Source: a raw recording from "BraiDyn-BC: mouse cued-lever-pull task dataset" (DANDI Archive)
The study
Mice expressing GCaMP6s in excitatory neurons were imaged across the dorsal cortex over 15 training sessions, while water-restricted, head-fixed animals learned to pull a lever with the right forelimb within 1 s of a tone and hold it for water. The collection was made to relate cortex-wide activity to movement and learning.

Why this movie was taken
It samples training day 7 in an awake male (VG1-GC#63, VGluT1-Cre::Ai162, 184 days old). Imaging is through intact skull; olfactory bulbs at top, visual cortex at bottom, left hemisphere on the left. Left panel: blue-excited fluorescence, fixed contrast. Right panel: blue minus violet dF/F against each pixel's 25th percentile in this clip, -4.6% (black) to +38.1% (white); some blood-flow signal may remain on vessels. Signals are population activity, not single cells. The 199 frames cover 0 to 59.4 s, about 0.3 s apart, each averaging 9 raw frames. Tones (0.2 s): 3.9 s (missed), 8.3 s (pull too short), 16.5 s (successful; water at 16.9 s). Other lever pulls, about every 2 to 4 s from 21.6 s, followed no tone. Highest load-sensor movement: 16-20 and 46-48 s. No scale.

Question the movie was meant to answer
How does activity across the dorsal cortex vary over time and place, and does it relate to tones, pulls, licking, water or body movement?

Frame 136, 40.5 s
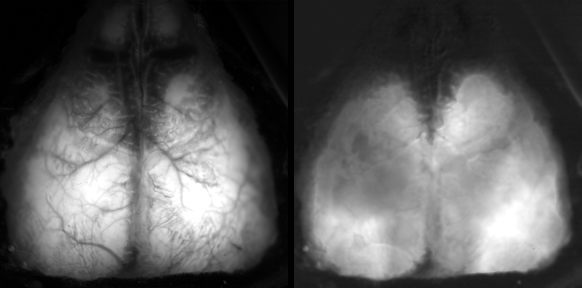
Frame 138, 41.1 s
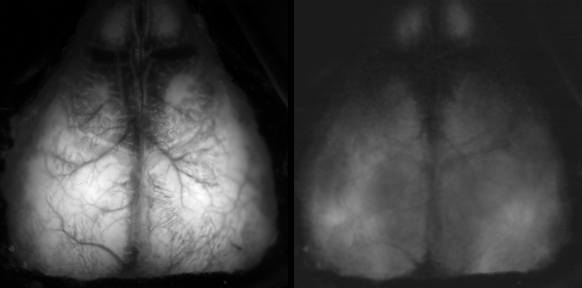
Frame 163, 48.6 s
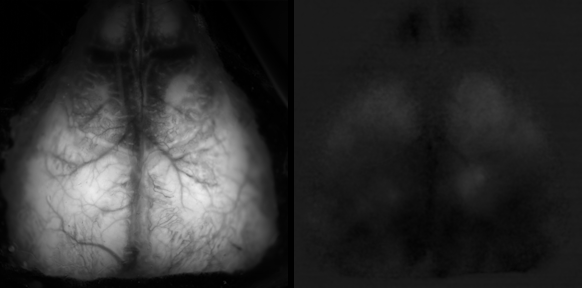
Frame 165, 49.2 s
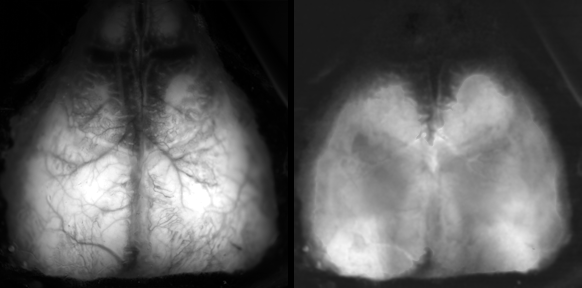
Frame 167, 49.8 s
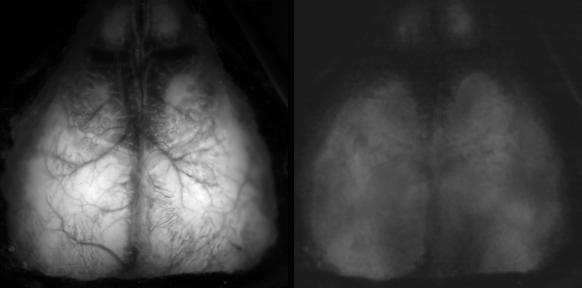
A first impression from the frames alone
The left limb-trunk patch, opposite the working forelimb, is the lower partner during several pull surges. Frames: a round dark patch is deeper on the left at 40.5, 45.6, 50.7 and 55.2 s, and still visible at 55.8 s. At 45.6 s it stands out as a single hole in otherwise rising cortex. By contrast the two sides are matched or the left is slightly higher in heavy movement at 18.0 s, so it is not simply a dead spot. Established: self-generated movement can reduce somatosensory responses. Inference: this could be side-specific gating or surround inhibition linked to the right-forelimb action. The notes looked only for a left-sided increase, so a left-sided decrease would have been missed.

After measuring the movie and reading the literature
Left limb cortex lower during right-paw pulls
In one minute from one mouse, the left limb area of the cortex was less active than the right during 14 of 18 right-paw lever pulls, but much of this was shared by the rest of the hemisphere, the part confined to that area was uncertain, and of three other mice only one was similar.

The tests that would establish gating could not be run: no touch map, passive movement, limb tracking, left-limb pullers or other sessions of this mouse. The test of other mice came out mostly against it.

What is seen: the left limb-trunk patch is lower than its right partner in 14 of 18 pulls (4 of 7 early, 10 of 11 late), and at the reader's frames for almost every ROI placement. It is higher in heavy movement at 18 s. The raw effect is linked to pulls: 16 of 18 after removing drift fitted on pull-free frames, 15 of 18 against each pull's own baseline, and the opposite sign in amplitude-matched pull-free frames (-1.38 against +0.84).

Raw-data handling is an unlikely source. Motion is at most 0.05 px, blue fluorescence agrees, and clipping is slight and would work the other way. A fixed percentile baseline cannot make a change within a pull. Averaging nine raw frames hides onset order but does not choose a side. The excerpt matters more: one minute, mostly uncued pulls, and all named frames are late, when quiet left minus right has drifted to -1.31.

The patch is not clearly special. The rest of the hemisphere is left-lower in 12 of 18 pulls, and the patch exceeds it in 11 of 18, or 9 of 18 after re-referencing. A quarter of mirror-paired discs are more negative, and lateral-posterior cortex has the larger deficit. The local contrast is lower on the left in 9 of 18 pulls. Against my reading, a remainder of 0.5 to 1.0 points survives hemisphere subtraction or regression (p 0.005 to 0.037, uncorrected), and 55.2 s is a local left deficit. The patch still rises 14-17% at the large surges, so suppression is not shown.

In four other awake movies (three mice), left is lower in 2 of 15, 7 of 16, 0 of 13 and 10 of 14 pulls; one reverses and one partly agrees, with a patch-beyond-hemisphere deficit in 11 of 14.

I conclude, at 0.6, that a pull-linked hemisphere-wide imbalance, exaggerated late by drift, is what the reader saw. A truly local left deficit is possible (0.25); gating as its cause is untested. Nearest is PMC6510533, largely bilateral activity with weaker lateral coupling; it has no signed pull asymmetry. The source passages read do not compare sides.

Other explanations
1. Patch-specific, pull-linked lower recruitment on the left (includes gating or surround inhibition). For: raw effect is pull-linked after drift removal (16 of 18) and absent in amplitude-matched pull-free frames; remainder p 0.005-0.037; 9 of 11 late pulls; other6 11 of 14. Against: 2 of 7 early pulls; 9 of 18 after re-referencing; opposite sign in other5 and none in other3, other4; the patch rises. As a phenomenon about 0.25; as gating specifically about 0.1, since no inhibition, touch response or passive control was measured.

2. Different use of the two hindlimbs, trunk or left paw in this mouse. For: late dominance, sign flip in heavy movement at 18 s, mouse-to-mouse sign changes. Against: no direct evidence; limb tracking exists in the dataset but not in the clip. It is a possible cause of either account above, not separable here.

3. Aberrant brief large events of GCaMP mice. For: peak prominences of 20-25% at six to seven peaks with half-widths mostly 0.6-0.9 s. Against: the source reports none, such events are nearly always symmetric, and 0.3 s frames cannot resolve their width. About 0.05.

4. Display, motion or baseline artefact. Against: motion at most 0.05 px; blue-only agreement; patch maximum 24%, below the 38% ceiling; fixed offset removed by re-referencing. For: right-hemisphere clipping is slightly greater at pulls (0.29% against 0.09%), which would understate, not create, the effect; haemodynamic residue in the drift is untested. About 0.05.

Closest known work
Nearest: PMC6510533 (opened in passages): dorsal-cortex activity is largely bilateral, with correlation falling away from the midline. Same: bilateral dominance medially and more asymmetry laterally. Differs: visual task, held-still periods, no signed left-right difference at forelimb pulls. What is left as new is only the signed, pull-linked left deficit in this clip, in one mouse and weakly in another.
PMC8253780 (opened in passages): barrel cortices decorrelate during whisking. Same: coupling depends on movement. Differs: electrophysiology, no sign.
PMC9671502 (opened in passages): widefield imaging of right-paw self-initiated pulls, limb cortex most informative. Differs: passages read give no left-right comparison of this patch.
PMC5604087 (opened in passages): aberrant events, nearly always symmetric; a rival only.
PMC12307678 (opened in passages): source.
Abstract or title only: PMC12370711, PMC10097678.

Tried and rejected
Run: motion, three ROI definitions, ring contrast; mirrored maps, hemisphere regression, circular shifts, disc ranking; blue-only and five other movies; 256-placement jitter and quiet-frame drift; patches excluded from hemisphere, pull-free drift removal, per-pull re-referencing, amplitude matching, clipping, early against late; same in four awake movies with ROI jitter.
My first draft leaned on drift and on hole-side reversal; a check shows the raw pull effect survives drift removal and is absent in matched pull-free frames, so drift is kept only as exaggerating the late frames.
Multiple analyses were made without correction for multiplicity; p values come from shifts within one clip. The 21 pull-free matched frames form only a few episodes, mostly early.
Could not be run: atlas registration, touch mapping, left-limb pullers, passive movement, limb tracking, other sessions of this mouse, violet alone. Patch identity as limb-trunk is inferred from position and activation in heavy movement.

